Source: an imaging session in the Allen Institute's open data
# VIP cells in visual cortex respond more to a picture the longer it has been away

A mouse trained on one set of eight photographs is shown eight it has never seen. In its primary visual cortex, a group of 33 inhibitory neurons has been fairly quiet for some minutes, although the animal is running fast. As the first new picture appears they start to pulse with every flash. An hour later the same pictures draw only two-fifths of the early response.

That looks like a simple novelty signal wearing off, but these cells do something more specific. Two of the eight pictures, just as new as the others, drive them only weakly. A picture that has been away for a couple of minutes draws a response about half as large again as one seen half a minute ago. The cells quieten when the mouse collects a reward, although their cell type can be excited by reward. And as the picture responses fade, a minority of cells responds more and more to the absence of a picture.

## The cells and the experiment

The neurons express vasoactive intestinal peptide (VIP). Other work has shown that VIP cells mainly inhibit somatostatin interneurons, which inhibit the dendrites of excitatory cells and also inhibit VIP cells in return. Active VIP cells can therefore release the local circuit from inhibition. In the task used here, they are driven by novel images but suppressed by familiar ones, and they ramp up when a familiar image is left out (Garrett and colleagues, eLife 2020). This session catches them during their first hour with a new set.

The mouse was a five-month-old female, head-fixed on a running disc, in the Allen Institute's Visual Behavior project. Her VIP cells carried the calcium indicator GCaMP6f and were imaged 31 times a second in one plane, 175 µm deep, in layer 2/3. An image flashed for a quarter of a second every 0.75 s, with grey in between. It repeated until it changed to another, and a prompt lick after a change earned water. The hour held 214 changes and 170 omitted flashes. Five minutes of grey screen came before and after, followed by ten showings of a 30-second film.

The mouse worked for 45 minutes and caught 95 of 128 changes (74%). She also guessed a great deal, starting a bout of licking about every 4.6 s, and she licked on 5 of 18 sham changes. Then she quit, and caught none of the remaining 86 changes. She ran for 94% of the hour, faster after quitting than before (34 against 25 cm/s).

Activity is given as the percentage rise in fluorescence above a cell's baseline, the level of its quieter moments (% ΔF/F). A "response" is the further rise produced by one flash, averaged over cells unless stated otherwise. All measurements come from this one session.

## 1. Being new is not enough: the cells share six strong images and two weak ones

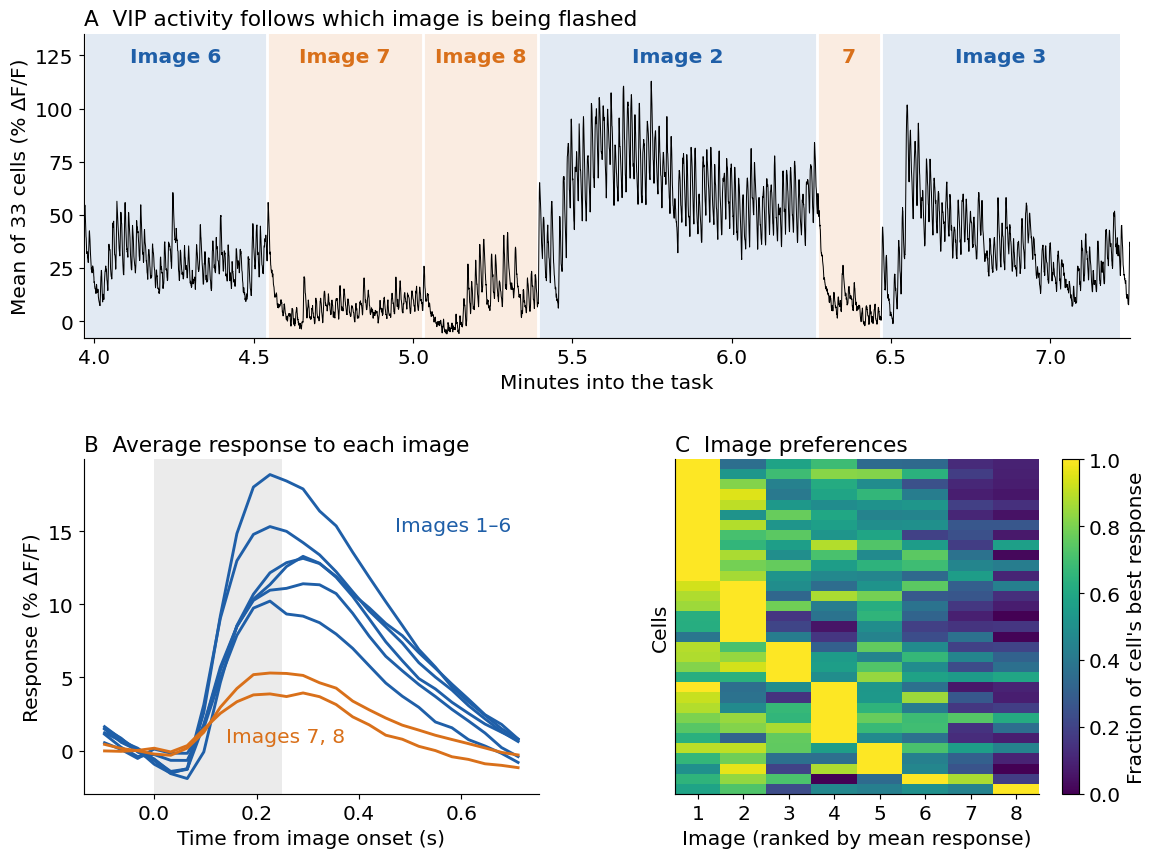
All 33 cells followed the flashes. The typical cell reached half its peak 0.12 s after image onset and peaked at about 0.26 s. The average response was 9.5%. With all the glow from surrounding tissue subtracted it was still 8.1%, and only the weakest cell lost its response.

Which image was flashing mattered greatly. Six images gave responses of 8 to 16%, while the other two, numbered 7 and 8 in the figure, gave 4.5% and 3.4%. Thirty-two of the 33 cells responded less to this pair than to the rest. Because calcium accumulates across flashes, the population stepped between high and low levels for tens of seconds at a time (panel A). It averaged 32% during repeats of a strong image and 9% during a weak one, at nearly the same running speed.

Within this shared pattern the cells had tastes of their own (panel C). Thirty-one distinguished among the images. A cell's preferences in one half of the data matched its own in the other half (median correlation 0.87) better than another cell's (0.48). The pattern across cells identified the image on 56% of held-out single flashes, where chance is 12.5%; the population's mean response managed only 22%. One cell opposed the consensus outright. Its favourite was image 8, to which it gave 20% while the typical cell gave under 3%.

These VIP cells thus carry information about what is on the screen. The likely source is excitation pooled from nearby pyramidal cells, with each VIP cell drawing a somewhat different sample. The weak images may offer this patch of cortex little to respond to, or may recruit more somatostatin inhibition. VIP and somatostatin cells are known to have complementary contrast preferences (eLife 2020, PMC7591255), but the pictures were not available to test that explanation.

## 2. The response fades within the first hour

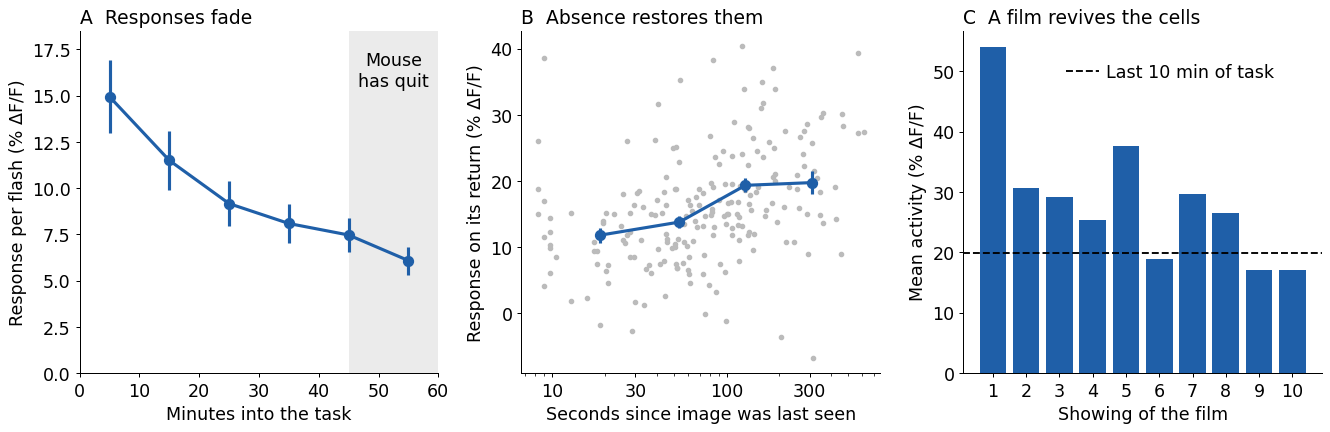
The response per flash fell from 14.9% in the first ten minutes to 6.1% in the last ten, with the eight images weighted equally (panel A). Every cell declined. Most of the fall came while the mouse was still working: by minutes 35 to 45 the response was already 8.4%. The decline was at least as steep among flashes seen while she ran without licking.

First sight was effective, but not clearly special. For the seven images that entered as a change, the first flash ever gave 34% on average, against 22% for their later returns within the first 20 minutes. All these debuts fell in the first six minutes, however, and they were not reliably larger than expected for a long-absent picture so early in the session.

The cells had not bleached. Their baseline fluorescence rose by about a tenth over the session. When the film began, after five minutes of grey, mean activity over its first showing reached 54%, close to the 63% of the task's first half-minute and far above the 20% of its last ten minutes (panel C). The film then lost its effect too. Its last two showings gave 17%, at almost the same running speed as the first.

A gradual weakening of the visual drive from much-repeated stimuli would explain this. So, in part, would falling arousal. Elapsed time and number of exposures rose together and describe the decline equally well, so the fade alone does not prove a memory for particular pictures. The next finding is better evidence.

## 3. A picture regains some of its power after a minute or two away

Images came back after irregular absences, from 8 seconds to 10 minutes. The longer an image had been gone, the more strongly the cells greeted it (panel B above). After less than 30 s, the first flash gave 12%. After 30 to 90 s it gave 14%, after 90 to 200 s it gave 19%, and after longer absences 20%. These values allow for which image it was, the time in the session, running, time since reward and the preceding stimulus. Without those allowances the contrast was larger.

Across 207 returns the correlation with length of absence was 0.33, a value never reached in 5,000 shuffles. It had the same sign in all 33 cells. It was as strong after the mouse quit (0.34) as while she worked (0.33). Absence did not undo the hour's fade, though. Pictures away for more than 90 s gave 25% in the first 20 minutes and 16% in the last 15.

The effect belonged to the returning picture. Absence did not predict the responses to flashes shortly before the change, as it would if the animal simply happened to be more alert. Neither the time since the last change nor the length of time the other images had been away predicted the response. A smaller advantage persisted over the next several repeats.

The circuit therefore holds an image-specific trace that outlasts dozens of intervening flashes of other pictures. It wears off over minutes, although the returns are too scattered to show when recovery ends. This is far longer than the half-second of memory the task demands. A plausible mechanism is slowly recovering adaptation in the excitatory cells that represent each picture, or in their synapses onto VIP cells. General fatigue of the VIP cells would not do, since it would affect all pictures alike. Whether the trace lies in this area or is inherited from another is unknown.

## 4. The cells register a change whether or not the mouse acts on it

The first flash of a changed image gave 16.5%, against 8.6% for the flash before it. The increase was individually reliable in 28 cells. Allowing for calcium left over from earlier flashes reduces the ratio from 1.9 to about 1.5.

This signal was no larger when the mouse acted. While she worked, changes she caught gave 20% and changes she missed gave 22%, a difference within noise. On 20 of those 33 misses she did lick, but too late; the 13 she let pass gave 23%. After she quit, all responses were smaller, but a change still doubled them. She also caught changes to the two weak images about as often as changes to the strong ones (21 of 30 against 74 of 98).

The change response is most simply read as the arrival of unadapted input, probably the same process that gives the recency effect. It shows no sign of being a decision. One caution is that some of this mouse's catches were probably lucky guesses, which would blur any link between cells and choice.

## 5. The cells quieten when the mouse stops to lick

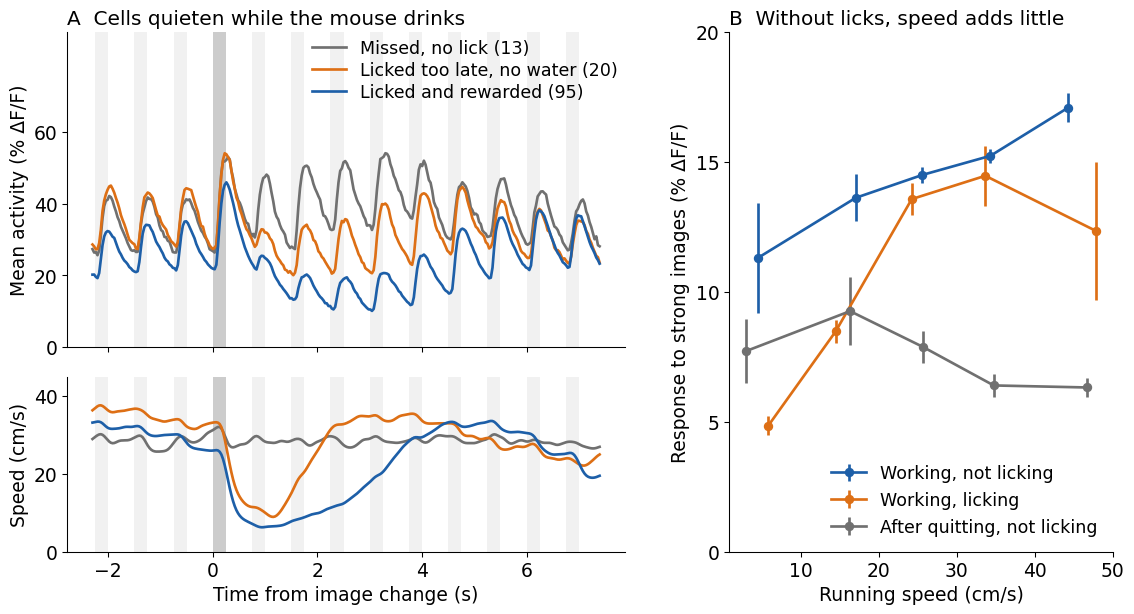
After a caught change the mouse braked and drank. The population barely answered the next flash and gave about half its usual response to the following two (panel A, where shading marks flashes and the darker band marks the change). Mean activity fell from 28% before the change to 16% between 1.5 and 3.75 s after it. All 33 cells fell, 18 of them reliably. Responses recovered after about four seconds, as she got back up to speed. When she ran on through a change without licking, activity rose instead, from 34% to 43%.

Water was not needed. When she braked and licked too late to earn it, activity fell from 36% to 29%. When she licked with no change on the screen, the response to the next flash was halved, from 12% to 6%, and it was lower in every cell. It recovered within two flashes. Once licking and speed were allowed for, reward had no further detectable effect.

This contrasts with the finding that reward activates most VIP cells across the cortex, including visual cortex, in mice first learning an auditory task (Szadai and colleagues, eLife 2022). Those authors note that earlier work in highly trained mice found no such response. Here the mouse was well trained, and taking a reward meant interrupting a run. A guess is that stopping to lick briefly withdraws a movement-related drive that VIP cells need in order to answer visual input.

Licking also shifts the brain slightly. Simple dimming is an unlikely explanation, because licks during the weak images, when there was little activity to lose, left the typical cell's fluorescence almost unchanged. Squinting or eye movements during licking remain possible.

## 6. Running speed matters less than it first seems

VIP cells are well known for being active during locomotion (eLife 2016, PMC5030095). At first sight these cells agree. While the mouse worked, all 33 responded more when she ran faster, with a median correlation of 0.19.

Most of that relation came from the stops to lick. Away from licks and rewards, only 10 cells kept a reliable positive relation, and the median correlation fell to 0.06. Allowing for image and time in the session, the response to strong images without licking rose modestly, from about 14% at 17 cm/s to 17% at 44 cm/s (panel B above). After she quit, no cell responded reliably more at higher speed, and several responded less.

Running alone did not produce the high early activity. The cells averaged 13% on the opening grey screen at 38 cm/s, against 40% in the first ten minutes of images at 23 cm/s. That grey value leaves out the first minute, which opened with the session's largest burst, an unexplained surge to about 160%. By the end, activity on grey (18%) nearly matched that in the task (20%).

Licking and braking are hard to pull apart. At matched speeds of 10 to 20 cm/s, responses were 8.6% around licks and about 14% otherwise. But this gap shrank to an unreliable 13% against 15% among flashes with the least brain movement, and licks made at 20 to 40 cm/s had little effect. The suppression is best assigned to the whole act of stopping to lick.

The shallow speed relation would fit a locomotion input that works largely as a switch and was almost always on in this mouse. Cholinergic axons in visual cortex have been reported to carry such a binary signal (eLife 2024, PMC11281783). She stood still too rarely to give a good comparison with true rest.

Something else also moved the cells together. With image, speed, licking and time accounted for, pairs of cells still had a median flash-to-flash correlation of about 0.3, or just under 0.2 with all surrounding glow subtracted. Arousal is a natural candidate, but no pupil or eye measurements were available.

## 7. A minority answers missing images, and does so more as the hour passes

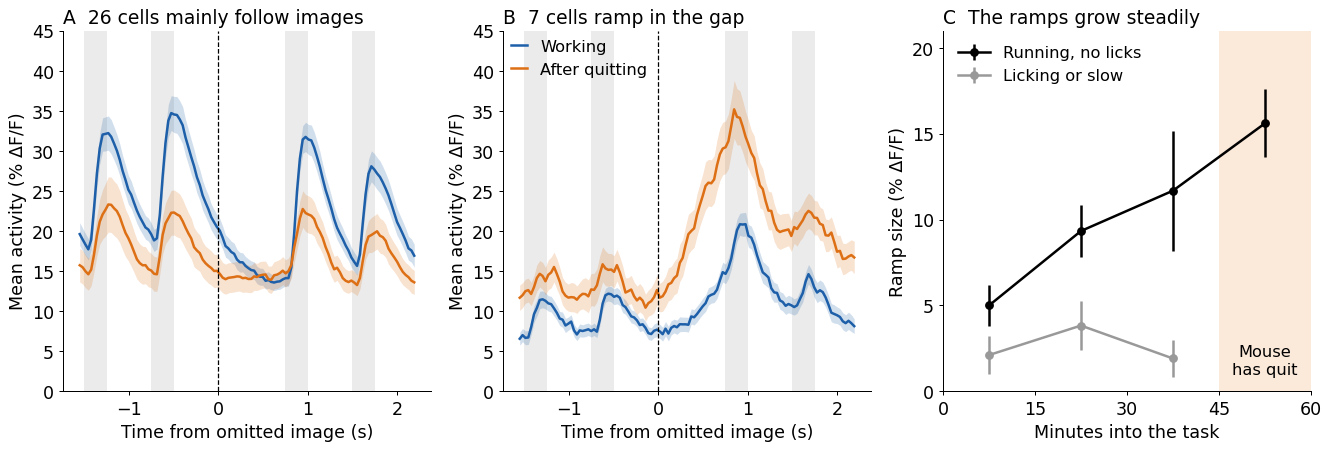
When a flash was omitted, calcium in most cells decayed or stayed level (panel A). Seven of the 33 clearly did the opposite. Their activity climbed through the gap and peaked about 0.9 s after the missing flash, just after the next image arrived (panel B). The same seven stood out in half of the omissions and ramped again in the other half. They were among the poorer responders to pictures, averaging 4% against 11% for the rest, although the decay of a large response could hide a small ramp.

Flashing images seemed to hold these cells down, chiefly late in the hour. At the start of the task the typical ramping cell was no brighter than on the neighbouring grey screen, while the typical other cell was 18% brighter. At the end the typical ramping cell was about 7% dimmer than on grey, and the typical other cell was unchanged. About five cells, most of them ramping cells, were dimmer than on grey at both ends, by up to a quarter. A cell could thus give a small pulse to each flash and still be suppressed overall.

The ramps nearly tripled, from 5.2% while the mouse worked to 15.0% after she quit. They grew in all seven cells, and several more cells began to show small ramps. Over the hour, the seven cells' image responses halved. The late population had moved some way towards the pattern known for familiar images, with weak flash responses and strong ramps.

The growth began well before she quit, but licking masked it. Omissions near licks or halts gave ramps of only about 3% while she worked. During running without licks, the ramps measured 5%, 9%, 12% and 16% in successive quarters of the hour (panel C). The rise was already reliable within the 45 working minutes (correlation with time 0.39, 54 omissions), and quitting added no detectable step. This would fit familiarity developing within an hour, but slowly changing thirst or arousal could do the same.

The ramp need not be a prediction error. Electrical recordings in this task suggest that ramps in visual cortex are an after-effect of the previous image, which runs on when the next one fails to come (Science Advances 2025, PMC12094227). Release from image-driven inhibition, perhaps from somatostatin cells, would fit the low task activity of these seven cells.

## What this suggests about the circuit

In this mouse, VIP activity depended on how well a picture suited the local cells, how long it had been out of sight, how far the session had advanced, and whether the animal had stopped to lick. It said little about whether she would report a change.

If these cells disinhibit their neighbours, as other work indicates, then that release would be greatest for effective pictures not seen lately, in pulses timed to each flash, and it would weaken during drinking. Such a rule could steer amplification or plasticity towards input the cortex has not recently processed. That remains a hypothesis, since neither somatostatin nor excitatory cells were recorded. It predicts that somatostatin cells in the same patch should respond most to a picture that has only just been seen, and least to one returning after a few minutes.

